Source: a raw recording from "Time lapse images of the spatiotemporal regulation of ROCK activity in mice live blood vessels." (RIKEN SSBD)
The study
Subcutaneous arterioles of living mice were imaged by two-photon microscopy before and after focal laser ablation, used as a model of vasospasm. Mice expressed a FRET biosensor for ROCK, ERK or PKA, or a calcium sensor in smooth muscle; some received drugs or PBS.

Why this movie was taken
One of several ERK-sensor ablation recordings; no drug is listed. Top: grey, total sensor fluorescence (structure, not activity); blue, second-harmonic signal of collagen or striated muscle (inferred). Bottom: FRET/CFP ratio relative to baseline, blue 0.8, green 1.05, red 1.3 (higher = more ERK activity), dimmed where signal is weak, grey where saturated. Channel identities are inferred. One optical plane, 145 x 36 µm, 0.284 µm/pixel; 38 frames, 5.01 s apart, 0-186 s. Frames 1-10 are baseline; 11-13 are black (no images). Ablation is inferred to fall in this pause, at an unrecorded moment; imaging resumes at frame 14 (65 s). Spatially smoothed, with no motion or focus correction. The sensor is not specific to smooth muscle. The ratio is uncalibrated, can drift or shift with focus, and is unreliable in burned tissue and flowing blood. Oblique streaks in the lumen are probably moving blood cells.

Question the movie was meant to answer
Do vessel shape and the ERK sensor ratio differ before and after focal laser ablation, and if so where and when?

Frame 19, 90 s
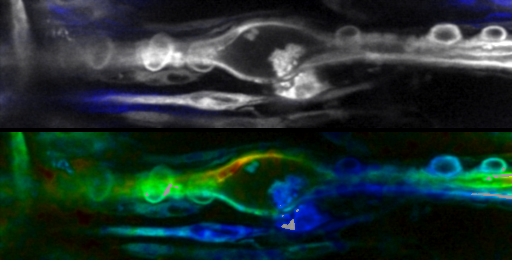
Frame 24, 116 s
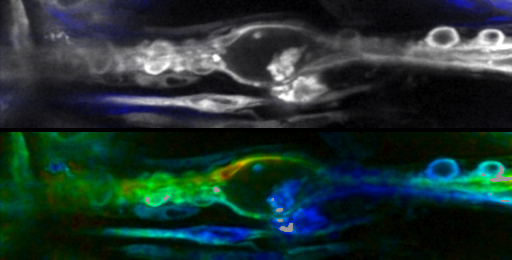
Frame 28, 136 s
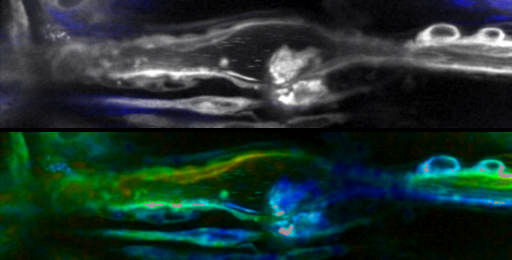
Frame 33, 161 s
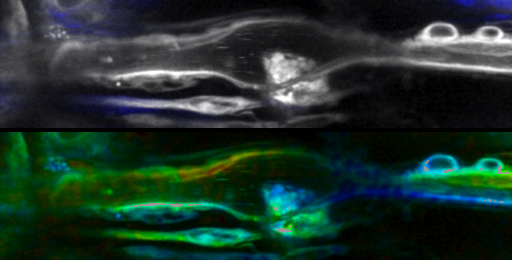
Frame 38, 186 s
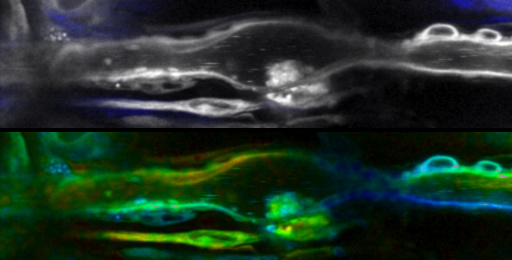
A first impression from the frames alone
Sensor ratio rises first in the outer plug and lags in the luminal plug. Seen: both parts start low. The outer clump climbs from about 126-136 s to about 1.07 at 186 s, while the luminal part stays lower and only reaches about baseline. The luminal part repeatedly enlarges and shrinks, whereas the outer part is more stable. Known: haemostatic plugs have a densely packed, strongly activated core with thrombin and a looser shell, and thrombin can activate platelet ERK. Inference: the ratio may map time since capture or the core-to-shell activation gradient, with fresh platelets keeping the luminal part low.

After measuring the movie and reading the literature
Injury plug's outer part shifts signal first
In one laser-punctured small artery, the ERK-sensor signal of the clump sealing the hole rose first outside the vessel wall and later inside the blood channel, but most of the tissue structures measured outside the vessel rose over the same time, so the change may not belong to the clump itself.

The tests that would show platelet ERK activation (a platelet label, a dead sensor, a MEK or thrombin inhibitor) cannot be run on these data, and the specificity check that could be run went against a plug-only cause. What stands is an order of events in one plug.

When an arteriole is punctured, platelets seal the hole with a packed, strongly activated core near the injury and a loose shell facing the blood. Here a granular clump spans the lower wall. Its outer part sits at the bottom of the colour scale (at or below 0.82) until about 106-111 s and climbs to 1.076 at 186 s. The luminal part stays near 0.85-0.87 until about 146 s and reaches 0.99. The outer part passes 0.90 at 141 s, the luminal tip at 176-186 s, for every one of ten settings of the wall line and threshold. Next to the wall the lag is 0-20 s and depends on where the line is drawn, so I do not claim a smooth gradient inside the lumen. The outer part begins lower and overtakes at about 126-131 s; the colour floor hides when it really starts.

The luminal part swells and shrinks, and its ratio falls as it swells (rho -0.86); the outer part does not follow (rho -0.10). Some of the lag is therefore exchange of low-ratio material. That the material is fresh platelets is inferred.

Five of seven structures outside the vessel, including one on the opposite side, rise by 0.14-0.21 in the same period. Two rise by only 0.05, and wall and distal regions by 0.00-0.10. A spindle-shaped cell rises along its whole length at once, not as a wave from the wound. This could be ERK responding to a shared wound signal, or recovery from heat, pH, leaked blood or a focus shift. I give each about 40%. Splitting the channels did not decide.

Processing could distort the values: smoothing mixes signal across 1-2 µm, the scale is clipped at 0.8, one plane is shown and focus is uncorrected. Neither saturation nor repeated frames makes the order.

No other movie tests it (0 of 3). In 200625_06 a luminal plug stays at 0.855-0.90 for about 90 s, in keeping with low luminal platelets, but is heavily saturated.

The nearest paper opened, PMC7383902, already reports rapid ERK activation in the core of contracting platelet aggregates in such mice; its primary source and the paper behind these data were not available. What may be new is the outer-before-inner order across the wall and the parallel rise in tissue, seen once.

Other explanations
1. Non-ERK recovery or optical change on the tissue side (about 40%): heat, pH, ions, oxygen, leaked blood, or focus. For: 5 of 7 extravascular structures rise together, and the spindle cell's three thirds reach half-rise at the same time (161 s), with no wave leaving the wound. With an assumed equal channel weight, CFP falls in the outer clump (0.25 to 0.21) while FRET is nearly flat (0.20 to 0.22), and both fall in the spindle cell. Against: 2 of 7 structures and the low downstream wall hardly recover; values go above the baseline median. The same parallel rise would also follow from real ERK activation by a shared wound signal.
2. Time since capture without a location effect (a component of either reading, not separately weighted). For: stable outer part, exchanging tip, ratio-area coupling. Against: a luminal part is also present from 65-75 s, yet 2-4.5 µm from the wall it lags 15-20 s; cell exchange there was not tracked.
3. Changing composition of the luminal part alone (about 10%). For: rho -0.86. Against: weak coupling near the wall (-0.28) and a lag there in most settings.
4. Saturation, colour floor, smoothing or hand-drawn masks (about 10%). The floor hides the onset and smoothing mixes values over 1-2 µm, but outer-before-tip held in 10 of 10 mask settings and in unsaturated pixels.

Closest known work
Nearest opened: PMC7383902 (passages read), a review summarising Hiratsuka et al. 2017 J Thromb Haemost (doi 10.1111/jth.13723; not found in the open collection, not opened). Same: ERK FRET mice, ERK rapidly activated in the core of contracting platelet aggregates. Left as possibly new: the outer-before-inner order across the wall in one plug, and the parallel rise in extravascular structures; the full paper may contain either.
- PMC7664321 (passages read): packed P-selectin core, looser shell, thrombin mainly in the core; no ERK imaging in the passages.
- PMC13004377 (passages read): model of core confinement, allows extravascular thrombin; no ERK sensor.
- PMC5802762 (passages read): in vitro bleeding model, plug contraction; no ERK in the passages.
- PMC6387119 (passages read): ERK waves from skin wound edges; different tissue. Here no wave was seen along the spindle cell.
- PMC3591806: could not be opened.

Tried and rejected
- Saturation as source of the outer rise: rejected, the unsaturated half matches.
- Repeated frames: none besides black frames 11-13.
- Whole-field drift: rejected as sole cause, left edge +0.01, lower right wall +0.00. A drift limited to extravascular structures is not rejected.
- Outer rise as a by-product of luminal swelling: not supported (rho -0.10).
- My own claim that only one neighbouring cell rises: withdrawn, 5 of 7 structures do.
- My own claim of a layer-by-layer rise inside the lumen: withdrawn, not stable to the wall line.
- Wave from the wound along the spindle cell: not seen, same half-rise in all thirds.
- Resumed flow as trigger: open; streaks are obvious from 121 s, the clump is leaving the floor from about 111 s. A streak index was confounded by stationary cells and not used.
- Channel split: rests on an unknown weight, not decisive.

